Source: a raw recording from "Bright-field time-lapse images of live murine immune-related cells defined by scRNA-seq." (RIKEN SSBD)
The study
The depositors filmed single live mouse cells without labels, then isolated each with an automated cell picker and assigned its type by single-cell RNA sequencing. One set covers three cell lines (T cell, leukemia, hematopoietic progenitor); the other covers primary blood CD4+ T, CD8+ T and B cells.

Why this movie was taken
It is one of many in a collection pairing a cell's live appearance with its sequenced type. This cell was assigned to the leukemia line; the three lines were apparently imaged as a mixture (inferred from the file name). No treatment, stimulus or control is recorded; medium, temperature and substrate are unknown. Greyscale bright field, Nikon Ti2-E, 20x objective, one focal plane: brightness is optical contrast and depends on focus, not a reporter. 30 frames, 1 min apart, 0 to 29 min. The field is a 32 x 32 µm crop, enlarged 4x to 0.08 µm per pixel, with one fixed contrast. The crop appears re-centred on the cell in each frame, so travel across the dish cannot be read and neighbours or debris may shift. Any other cell in view is of unknown type.

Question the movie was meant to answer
What do the shape, outline and internal texture of this cell look like over about half an hour, and do they change?

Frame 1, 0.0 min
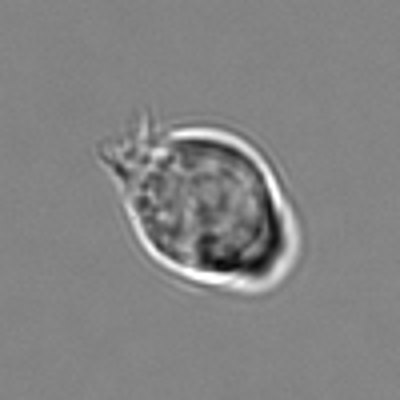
This is a single mouse leukemia-line cell, its identity assigned afterwards by sequencing, and it is alive and strongly polarised rather than resting as a sphere. In blood-lineage cells generally, a thin actin cortex under the membrane is tensed by myosin II. Where actin polymerises outward the membrane makes spikes or ruffles, and where the cortex weakens or detaches, internal pressure pushes out smooth blebs. A large nucleus usually fills much of such a cell, leaving limited cytoplasm for organelles.

Here the body is roughly 11 µm wide and about 18 µm long with its projections. One pole carries a tuft of fine spikes and folds reaching some 3 to 4 µm, next to granular cytoplasm that probably holds vesicles or mitochondria. The opposite pole swells into a smooth, rounded bulge, and the flanks between are taut and unbroken. The mottled, rounded central region is probably the nucleus, though no label confirms it. The dark crescent beside the bulge may reflect cell thickness and focus, or a knob lying over or under the body.

The tuft could be a trailing uropod with the bulge leading, or an active ruffling front with the bulge behind; one frame cannot decide. With no stimulus recorded, the film tests whether this polarity persists, turns or dissolves over half an hour.

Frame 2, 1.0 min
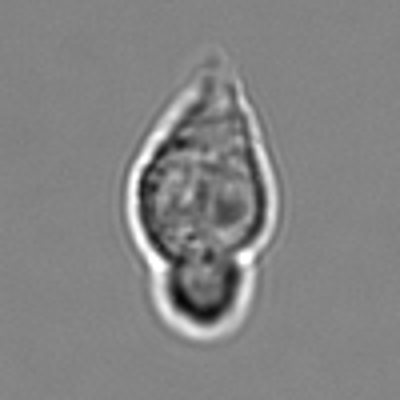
The cell now shows its smooth pole as a large, necked lobe and has drawn its opposite pole to a point, so its polarity looks sharper within a minute. It lengthens from about 18 to 23 µm, and a waist sets off a rounded lobe some 6 µm long. Its projected area also grows by about a quarter, so part of the lobe may already have lain over or under the body and come into profile as the cell levelled.

Alternatively, the smooth, granule-poor lobe is a fresh, pressure-driven protrusion: myosin II could squeeze the cortex and drive cytoplasm through a weak spot. The waist could be a contractile actin ring or simply the edge of intact cortex. Dark granules gather at the neck, while the mottled, probable nucleus stays behind it. Division is unlikely, given the small, one-sided lobe and its rapid appearance.

The spiky tuft has gathered into a tapered tip. Against the faint fixed background the body centre shifts about 5 µm but the lobe pole only about 2 µm, so the body may be swinging around a lobe held by the dish. Which pole leads is still open. If the poles are the same, the axis has turned by about 55°.

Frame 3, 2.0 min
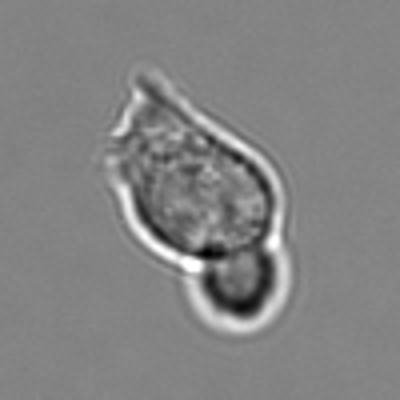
The cell is holding its lobe while the body swings around it: the lobe stays about 6 µm long, the neck about 7 µm across and the whole cell near 23 µm. Against the fixed background the body centre moves between 4 and 5 µm in a minute and the lobe about 2 µm. In other cells, simple blebs often swell and retract within a minute or two, so this lobe has probably rebuilt an actin cortex or was a stable knob from the start, though one-minute sampling could hide a cycle.

A dark, curved boundary now crosses the neck, thickest on one side where granules sat before, and the lobe beyond remains nearly granule-free. This could be old cortex left at the lobe's base, or the nucleus and organelles pressed against an opening too narrow to pass. With no measurable narrowing, it does not indicate pinching off.

The opposite pole has reopened from a single point into one long spike and a frayed corner, with an inward-curved edge between them. That fits membrane held at two points, by adhesion or actin, but attachment cannot be seen. The body has tilted by roughly 30° while the lobe itself barely turns, so the cell bends at its neck.

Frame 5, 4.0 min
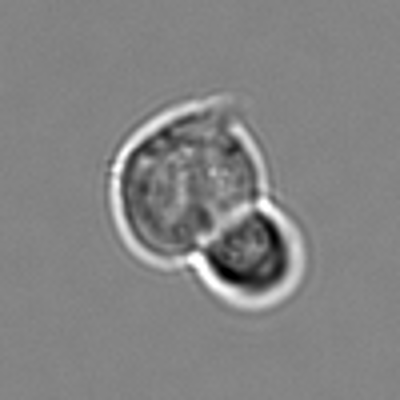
The cell has opened its neck and then formed it again, so the constriction is reversible rather than a step toward pinching off. At 3 min the lobe runs smoothly into one flank and the dark neck boundary has broken up. By 4 min the indentations are sharp on both sides, with a straight bright band between them, yet the neck is still about 7 µm wide. Myosin probably relaxed and then tightened the cortex there, although a membrane fold or tilt could also give the band.

The lobe, clear at 2 min, now holds mottled material, probably organelles carried in while the neck was open. This weakens my suggestion that the opening was too narrow for them. A faint arc near its tip may be older cortex left behind by a fresh bleb.

The body has rounded and the cell has shortened from about 23 to 18 µm. The frayed pole has shrunk to one tapered corner, now beside the lobe's axis rather than opposite it. Either that pole was remodelled or the body turned, so the two-ended polarity looks weaker.

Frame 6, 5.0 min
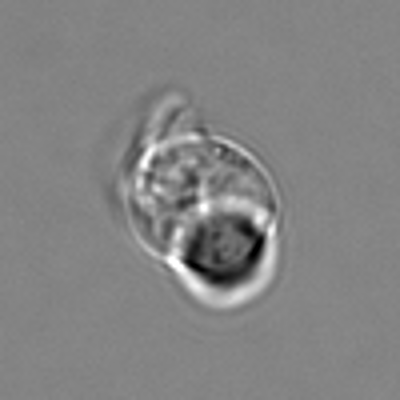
The cell is probably tipping its body over its lobe, rather than drawing the lobe in, and its two-ended axis has returned. The neck has widened from about 7 to 8.5 µm and one side is now nearly flush, again arguing against pinching off. The projected area falls by about 15%, and against the fixed background the lobe moves less than 1 µm while the body shifts about 2 µm. The band across the neck, straight a minute ago, now arches into the body. If the lobe lies partly above or below the body, this is its edge seen through; otherwise it may be a cortical sheet bowed inward by pressure from the lobe. The thinner body rim and the blurred opposite pole also suggest a change in height.

The body's pole opposite the lobe now carries blurred folds or fingers about 4 µm long, probably a ruffled tuft lifted out of focus. Thus the weaker polarity I read at 4 min was probably temporary, or a matter of viewing angle. The body's coarser mottling could be organelles shifting, but a new focal level would also produce it.

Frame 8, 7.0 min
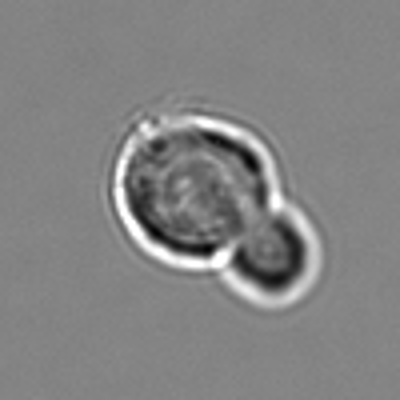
The cell pivots its body around a lobe that stays put, while its neck tightens again. Against the fixed background the lobe has kept within about 1 µm per minute since 4 min, yet the body centre swings nearly 4 µm between 6 and 7 min. The lobe is probably stuck to the dish. The neck narrows from about 8.5 µm to 7 µm at 6 min and 6 µm now, with the lobe still about 6 µm long, which favours tilt over real retraction at 5 min. Contraction of a cortical ring could narrow the neck, though rotation of the cell could add to it.

The arched band across the lobe's base is gone by 6 min, and grey cytoplasm now runs through the neck without a visible partition. That fits an overlapping edge better than a lasting cortical sheet, and the open passage still gives no sign of pinching off.

The tuft shrinks to a frayed notch, then to short knobs of about 1 µm, now nearly opposite the lobe, although folds may partly be out of focus. A mottled region about 7 µm across, probably the nucleus, lies on the body side of the neck, with granular cytoplasm between it and the knobs.

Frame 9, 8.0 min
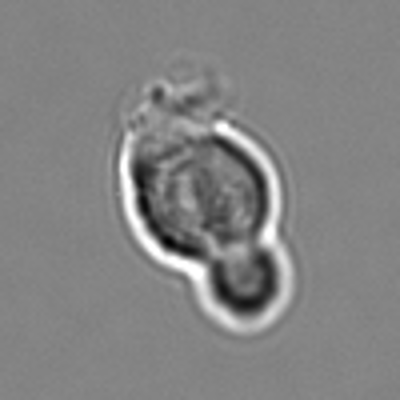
The cell has spread a broad, ruffled tuft from the pole opposite its lobe, where only knobs of about 1 µm showed a minute ago. Folds now reach some 4 to 5 µm over a base about 7 µm wide, where the smooth body outline is interrupted. Actin polymerisation could raise such folds within a minute. However, the tuft came and went between 5 and 7 min, so the cell may instead be tilting existing folds back into focus. Its broad, fan-like form suggests a ruffling front as much as a uropod.

The lobe stays near 6 µm long and the neck near 6 µm wide, so the tightening has paused. Grey cytoplasm still runs through the neck, with a paler patch but no clear partition. Tuft and lobe have both turned about 20 to 25° in the same direction. Against the fixed background the body centre moves about 3.5 µm while the lobe stays within 0.5 µm, so the cell is pivoting at its lobe rather than rotating about its middle. An adhesive rear could act as such an anchor, as uropods do in migrating T cells (PMC2276041). The probable nucleus remains on the body side of the neck.

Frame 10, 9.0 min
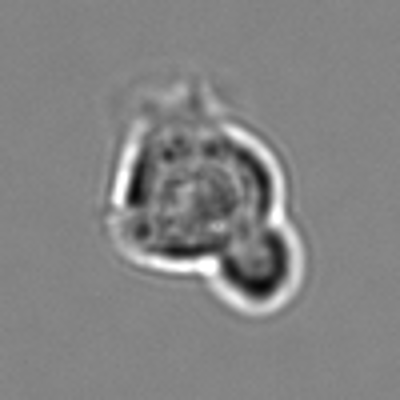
The cell bulges a low, rounded corner about 3 µm across between the tuft and the lobe. The taut, unbroken flank of a minute ago is interrupted there, and a dark granule about 1 µm wide, possibly a vesicle, sits inside. A small bleb at a locally weakened cortex would explain this. A fold rolling into view is the alternative, since the flanks on either side have also straightened and the whole body looks angular.

The lobe holds its size and its place: against the fixed background it moves less than 0.5 µm while the body centre shifts about 2 µm, so the body is swinging over an anchored lobe, by about 12°. The tuft barely changes direction, so some bending at the neck adds to the pivot. The neck is still 6 to 7 µm wide, with cytoplasm running through.

The tuft is now two blurred prongs, shortened or out of focus. Behind it, granules surround a mottled region about 7 µm across whose pale edge strengthens the case for a nucleus, still outside the lobe.

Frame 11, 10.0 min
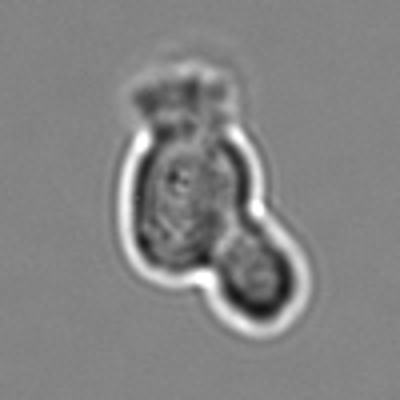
The cell is pulling away from its anchored lobe and stretching along its axis. Against the fixed background the body centre moves about 2 µm toward the tuft while the lobe stays within 1 µm. The lobe extends from about 6 to 8 µm, the whole cell lengthens from about 19 to 23 µm and the body narrows from about 13.5 to 11.5 µm. Traction at the ruffled pole against an adhesive lobe could do this; cortical contraction squeezing cytoplasm toward both ends, or a roll that lays the cell flatter, could contribute. The neck stays near 7 µm, so the lobe grows without the neck closing.

The tuft now forms a broad, frilled cap about 8 to 9 µm wide and 5 µm tall. Dark material inside suggests it contains cytoplasm, perhaps granules from its base, rather than membrane folds alone.

The corner bulge has vanished and that flank is smooth again, as expected of a short-lived bleb, though a fold rolling out of view remains possible. The lobe is more mottled, and a short pale band again partly crosses its base. The probable nucleus has lost its clear edge, so its position is now uncertain.

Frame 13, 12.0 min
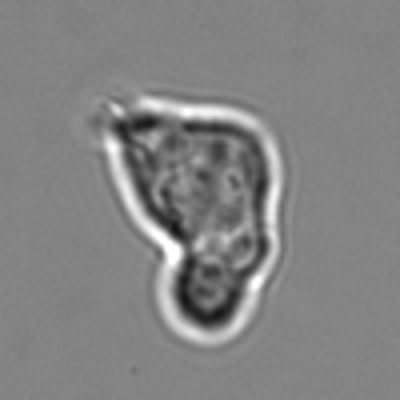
The cell has broken free of its anchor. Between 10 and 11 min the whole cell, lobe included, shifts about 12 µm against the fixed background, and by 12 min a further 8 µm with the ruffled pole ahead and the lobe behind. The lobe, stretched to about 8 µm at 10 min, shortens to 6 µm as it lets go, as expected of an elastic rear released from the dish. The first shift runs obliquely to the cell's axis, so drift in the medium may have carried it as well as its own traction.

By 11 min the 10-min cap has become a smooth, tapering end of the body. Cytoplasm may have filled it, or tilt brought it into focus. By 12 min that end is a frayed tip about 2 µm long, pulled to one corner. Meanwhile tip and lobe swing roughly 30 to 45° in opposite senses, toward the same flank, while the body broadens by about 1 µm. Rigid in-plane rotation cannot do this; uneven cortical contraction could, possibly with some roll.

A dark boundary crosses the lobe's base at 11 min but breaks up by 12 min. Rounded, pale-rimmed structures about 2 µm wide, probably vesicles, now sit at the neck, and the lobe holds dark granules, so organelles may be passing through.

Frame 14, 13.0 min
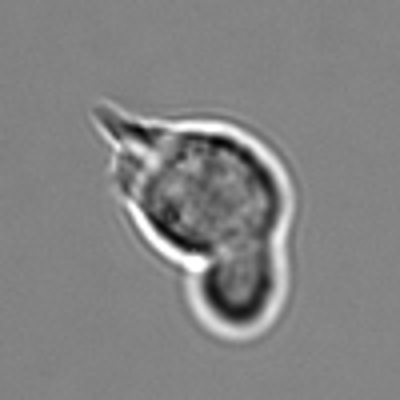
The cell has rounded up its body and drawn its contents away from the ruffled pole, leaving membrane folds there. A minute ago granular cytoplasm filled the body almost to the frayed tip. Now its inner edge curves across the base of this pole, and beyond it lie a tapered spike about 5 µm long and a thinner, ruffled fold. Cortical tension probably rounded the body, leaving excess membrane gathered here. The spike could also be new actin-driven outgrowth, or an existing fold tilted into focus. Against the fixed background the cell slows to about 2 µm in this minute, moving obliquely toward this pole with the lobe behind.

The lobe stays about 6 µm long while its neck narrows from about 8 to 7 µm, one side nearly flush with the body. Spike and body keep much the same direction as the frayed tip did, so the bend made by 12 min holds.

The pale-rimmed structures at the neck and the lobe's dark granules are no longer distinct. They may have moved back or left focus, which weakens my suggestion that organelles were passing into the lobe. Finer mottling now fills the body without a clear nuclear edge.

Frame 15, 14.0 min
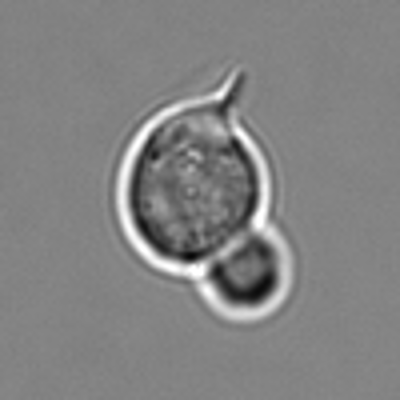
The cell has rounded its body into a smooth ovoid about 11 by 13 µm and set its lobe off more sharply. The neck narrows from about 7 to 6 µm and is now notched on both sides, with a pale, nearly straight band across it and dark margins facing it. Cortical contraction at the neck is the likely cause. The band could be a cortical sheet or simply two rounded compartments meeting edge-on. A similar band at 4 min later disappeared, so this is not evidence of pinching off.

The broad membrane folds are gone, leaving one thin spike about 3 µm long, probably because rounding took up the excess membrane. The spike points about 75° away from the old one, while the lobe moved about 15° the other way, reversing the bend toward the opposite flank. A roll around the lobe–body axis could do this, as could loss of the old spike and growth of a new one at the front. That makes the bend at 12 min less secure as evidence of uneven contraction.

The cell advances about 2 µm against the fixed background, away from its lobe, so the lobe trails.

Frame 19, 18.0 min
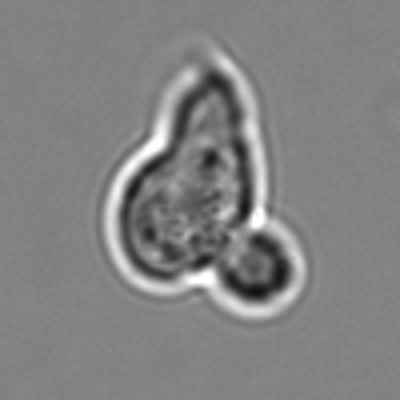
The cell has pushed a broad, cytoplasm-filled projection from its leading pole, with the change concentrated in the last minute. The spike of 14 min gives way to a ruffled cap and a finger about 5 µm long, then to a frayed edge. At 17 min a faint flap about 5 µm long stands beyond a rounded body. By 18 min it is replaced by a tapered extension some 7 to 8 µm long, open to the body, with a dark granule near its base. Myosin-driven contraction probably squeezed cytoplasm into the flap, or actin drove the extension forward. The body's narrowing and one-sided indentation fit contraction, though tilt into focus could contribute.

Against the fixed background the cell moves about 3 µm per minute from 14 to 17 min and 8 µm in the last minute, always with this pole ahead and the lobe behind. The broad ruffling pole, rounded body, narrow neck and trailing knob match the hand-mirror shape of migrating T cells, in which the knob is the uropod (PMC2276041). Drift in the medium could add to the speed.

The lobe stays about 6 µm long and the neck 6 to 7 µm wide. The pale band of 14 min breaks into patches, so again there is no sign of pinching off.

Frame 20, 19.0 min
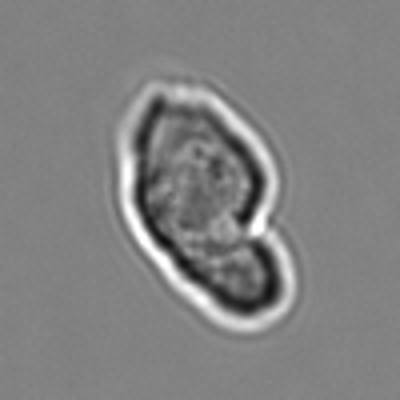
The cell body has flowed forward into its leading extension and smoothed one side of the neck, becoming a compact, elongated body with a single notch. Against the fixed background the body centre advances about 8 µm in this minute and now occupies the place where the tapered, 7 to 8 µm extension stood. The overall length hardly changes, and the front is a blunt, two-cornered end about 4 µm wide beyond the old tip. The indented flank below fills out. This looks like advance into the extension rather than its collapse, although drift and a roll could contribute.

The lobe follows by about 7 µm, still behind. At the neck, the flank opposite the notch now runs straight into the lobe, and the passage widens by about 1.5 µm. One-sided relaxation of the cortex would do this; a roll hiding the second notch is the alternative, as at 5 and 13 min. The lobe holds more mottled material, possibly organelles entering, behind an incomplete dark band at its base. The wider opening again argues against pinching off.

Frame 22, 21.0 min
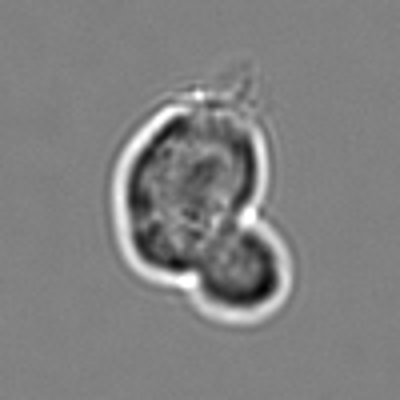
The cell has restored its two-sided neck and rounded its body while continuing to move with its lobe behind, about 10 µm by 20 min and 4 µm more by 21 min. By 20 min the second notch is back and the neck is about 7 µm wide. By 21 min this notch deepens as a full shoulder swells beside it, while the lobe stays near 6 µm long. Renewed cortical contraction could pinch this flank and push cytoplasm into the shoulder.

The leading pole raises a frilled cap with a stubby finger by 20 min, which shrinks to a thin flap and a faint spike about 4 µm long by 21 min. Because notch and tuft return together, a roll may have hidden both at 19 min, weakening my reading of one-sided relaxation at the neck.

Dark granules gather just behind the neck on the body side, perhaps held back by the constriction, although no clear partition is visible. Beyond them, a mottled oval with a dark patch persists from 20 to 21 min, probably the nucleus, so it rides ahead of the neck as in other migrating leukocytes. Pinching off remains unsupported.

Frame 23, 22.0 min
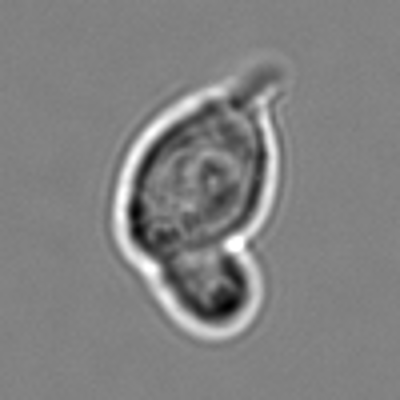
The cell has straightened and tapered toward its leading pole, while a smooth boundary now separates most of the body's contents from the lobe. It advances about 5 µm in the minute with the lobe following. The shoulder that swelled beside the neck a minute ago flattens, leaving a shallow notch on that flank, and the lobe swings about 20 to 25° while the leading finger changes direction little. Uneven cortical contraction could squeeze the shoulder and bend the cell, although a roll could hide the notch again.

The boundary bows toward the lobe and continues the line of the opposite flank. It could be the edge of a large nucleus pressed against the neck, or the body's own margin overlapping the lobe. Granules that lay behind the neck now cluster at the boundary's end, in the flattened shoulder, as if displaced by it. The neck remains near 7 µm wide, so pinching off is still unsupported.

The thin flap and spike give way to a blurred, blunt finger about 4 to 5 µm long and a small hooked corner. Cytoplasm may have filled an existing fold, but a focus change is possible.

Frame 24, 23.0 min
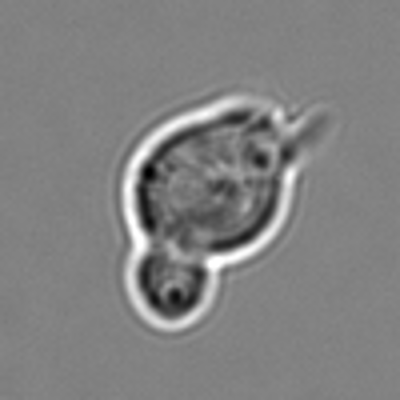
The cell has made one of its largest moves, about 12 µm in a minute, with the finger-bearing pole ahead and the lobe following by about 11 µm. It turns largely as a unit while rounding its body and restoring its two-sided neck. Lobe and leading finger swing about 20 to 30° in the same sense, and the central dark patch and granules along one flank shift roughly with them. This supports whole-cell turning in the viewing plane, with its axis intact, over new bending. Active crawling and drift in the medium could both contribute to so fast a shift.

The flank beside the neck is notched again and the neck narrows from about 7 to 6 µm. Cortical contraction probably tightened it, although some roll could expose the notch.

The smooth boundary seen at 22 min has broken up; grey cytoplasm and a pale patch now span the neck. A lasting partition is therefore unlikely, though a nucleus drawn back or an overlapping margin remain possible.

The lobe holds a sharper, pale-rimmed dark granule about 1 µm wide, and another sits at the finger's base; both are probably vesicles, with focus affecting their contrast. The blurred finger persists at 4 to 5 µm.

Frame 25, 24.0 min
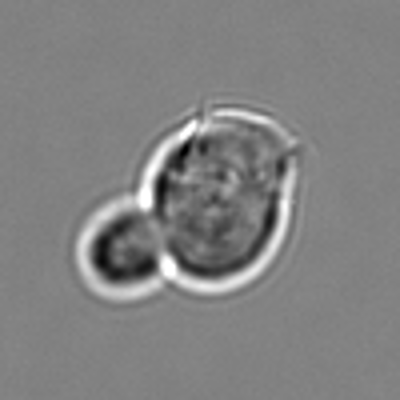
The cell slows and fills out its leading pole into a smooth cap while its lobe swings round behind. The body centre moves only about 2.5 µm, and the outline reaches to about where the tip of the 4 to 5 µm finger stood a minute ago, so the body has probably advanced into the finger's place rather than simply withdrawing it. Between two small notches, one with a spike of about 1 µm, the membrane bulges over roughly 8 µm with mottled contents beneath. Its thin rim lacks the dark inner margin of the neighbouring flanks, which fits a broad bleb or filled folds, though tilt could also hide a finger.

The lobe travels about 7 µm and changes direction by about 40°. Dark granules along the adjoining flank shift about as far in the same sense, if they are the same ones, so much of the cell probably turned together as its rear was drawn in behind a slowed front.

The neck is slightly tighter, about 5.5 µm, with a faint curved band across it. The lobe's softer rim and lost granule suggest that it moved out of focus, so an overlapping edge remains as likely as a partition. Pinching off is still unsupported.

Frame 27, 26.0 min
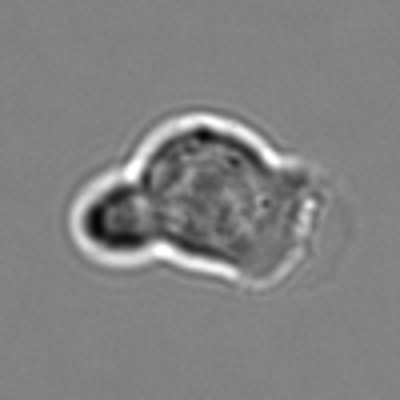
The cell has rounded up, gathered its leading pole into folds, then pushed cytoplasm out through that pole as it moved on. By 25 min the smooth cap is gone: the body is about 13 µm wide and nearly round, with a ruffled, dark-filled flap about 3 µm tall across the front, and the cell has moved only about 2.5 µm. By 26 min the body narrows to about 11.5 µm, one flank flattens, and a broad projection opens over a base of about 9 µm, extending some 4 to 5 µm. In that minute the cell and its lobe both advance about 6 µm in the projection's direction.

Contraction of the body cortex probably drove cytoplasm forward, repeating the fold-then-fill sequence at 18 min. The projection's clear, granule-poor corner has a faint rim, which fits a fresh bleb or a thin actin-driven sheet; tilt could add to the change.

The lobe stays about 6 µm long, while the neck widens slightly, to about 6.5 µm. Its curved band has gone and grey cytoplasm runs through, so a lasting partition is again unlikely. The lobe swings about 25°, then partly back, and stays roughly opposite the projection: the axis persists although the front is repeatedly remodelled.

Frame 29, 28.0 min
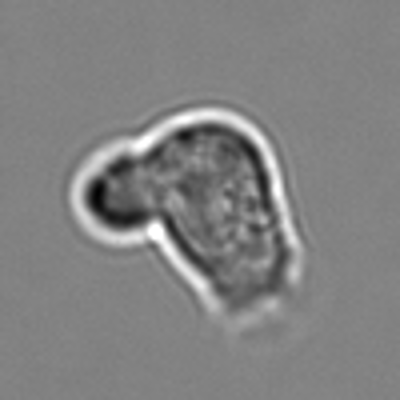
The cell has nearly stopped and bends sharply at its neck while turning its leading pole aside. Against the fixed background body and lobe move only about 1 to 2 µm per minute. The lobe barely changes direction, but the straight flank beside it hinges by about 15 to 20° each minute, and by 27 min the leading pole has swung roughly 45° toward that side. Rigid in-plane rotation cannot do this. Stronger cortical contraction along the inner flank, with the opposite front corner withdrawn, probably can, and a new protrusion on one side would have the same effect, though a roll could contribute. My 26-min reading that the front stays opposite the lobe therefore no longer holds.

The broad projection and its clear corner become a tapered, frayed end filled with mottled cytoplasm, then a blunt, blurred end by 28 min. This fits filling or re-covering of a short-lived bleb.

A boundary crosses the neck at 27 min but breaks up by 28 min as the passage reopens slightly, to about 7 µm, so pinching off remains unsupported. Granules now gather between the outer flank and the leading end; a faint pale edge along the inner flank may mark the nucleus.

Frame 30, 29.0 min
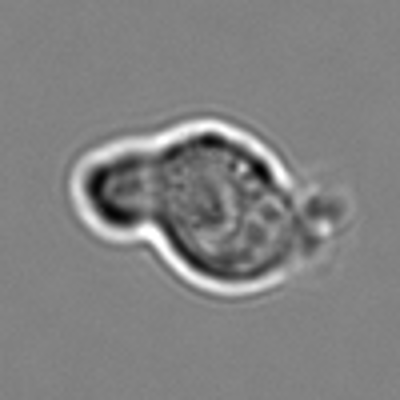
The cell has undone its bend and rounded its body, probably because contraction along the inner flank relaxed and cortical tension evened out, and it moves on by about 3 µm with the lobe behind. The inner flank, straight a minute ago, now bulges outward, and the leading pole swings back about 45° while the lobe changes direction by only about 15°. Granules near the outer flank shift in the same sense, so the body contents probably turned too, though some roll is possible.

The blunt end's cytoplasm has drawn back behind a curved margin, leaving a knobbed tuft about 4 to 5 µm long, as at 13 min. A pale arc around a mottled region with a dark patch strengthens the case for a nucleus on the body side. Two pale-rimmed compartments about 2 µm wide, probably vesicles or vacuoles, lie between it and the tuft.

The neck stays near 7 µm wide; faint bands cross it, but similar ones have broken up before. The lobe and neck have persisted since 1 min while the opposite pole was repeatedly remodelled, and no pinching off occurred. Since 11 min the cell has mostly travelled with the ruffled pole ahead, so that pole is probably the front and the lobe a uropod-like rear.

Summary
This mouse leukemia-line cell is polarised, with a restless, ruffled pole and a steady, necked lobe. At 0 min one pole bulged smoothly and the other carried a tuft. By 1 min the bulge was a lobe about 6 µm long, and it persisted to 29 min apart from brief stretching to about 8 µm at 10 min. Although the crop follows the cell, faint fixed background lets travel be recovered. From 4 to 10 min the lobe stayed within about 1 µm per minute while the body pivoted around it. Between 10 and 11 min the cell came free, shifting about 12 µm. It then moved on, mostly ruffled pole first and lobe last, ending about 65 to 70 µm from its anchor by 26 min, and nearly stopped before moving slightly again at 29 min.

The ruffled pole is therefore probably the front and the lobe a uropod-like rear, shaped by a tensed actin–myosin cortex. The front kept changing: a frilled cap at 10 min, a spike and folds at 13 min, a filled extension at 18 min and a knobbed tuft at 29 min. The neck varied between roughly 5.5 and 8.5 µm without progressive closure, so nothing pinched off. Tilt and rolling probably contributed to some shape changes.

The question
The movie answers the question clearly for outline and partly for internal texture. The cell is a two-part, polarised body: a rounded main compartment roughly 11–13 µm wide, a smooth lobe behind a neck, and a ruffled or spiky opposite pole. This plan persists from 1 to 29 min, while its details change within a minute; 7, 13, 22 and 29 min show it well.

The body is mottled and granular, with a probable nucleus outlined best at 7, 9 and 29 min. The lobe starts nearly granule-free but later holds some mottled material. Focus and tilt limit the texture reading. Other leukemia-line cells in the collection also show a dark knob opposite a ruffled pole, one with thin fibres running out behind the knob, while a progenitor-line cell is rounder. A few cells cannot show that these features distinguish the leukemia line.

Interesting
1. The lobe outlasts an ordinary bleb and first anchors the cell, then trails it. This matches the "hand-mirror" form of migrating T cells, with a ruffling front, rounded nuclear body, narrow transition zone and adhesive uropod (PMC2276041), although this lobe is larger than the 3 to 5 µm given there. I am confident of the anchoring and the trailing, less of the molecular identity. Adhesion imaging and uropod markers such as CD44 or ezrin–moesin proteins would test it.

2. The cell may have been released by traction: the lobe stretched at 10 min and shortened at 11 min as the cell jumped. Later speeds ranged from about 1 to 12 µm per minute. Crawling is supported by the varied speed and by a heading that turned with the cell's axis, but the first jump ran obliquely and a round cell in another movie drifts steadily at 6 to 7 µm per minute. Passive beads in the same well and myosin or actin inhibition would separate crawling from drift.

3. The front repeatedly gathers folds that then seem to fill with cytoplasm (17–18 and 25–26 min), each time as the cell moves forward 6 to 8 µm, and by 19 min the body has flowed into the 18-min extension. Between 21 and 25 min the lobe's direction turns by about 115° as the rear swings behind a turning cell, which looks like steering. Confidence is moderate, because tilt can imitate filling. Fast three-dimensional imaging with membrane and cytoplasm labels would help.

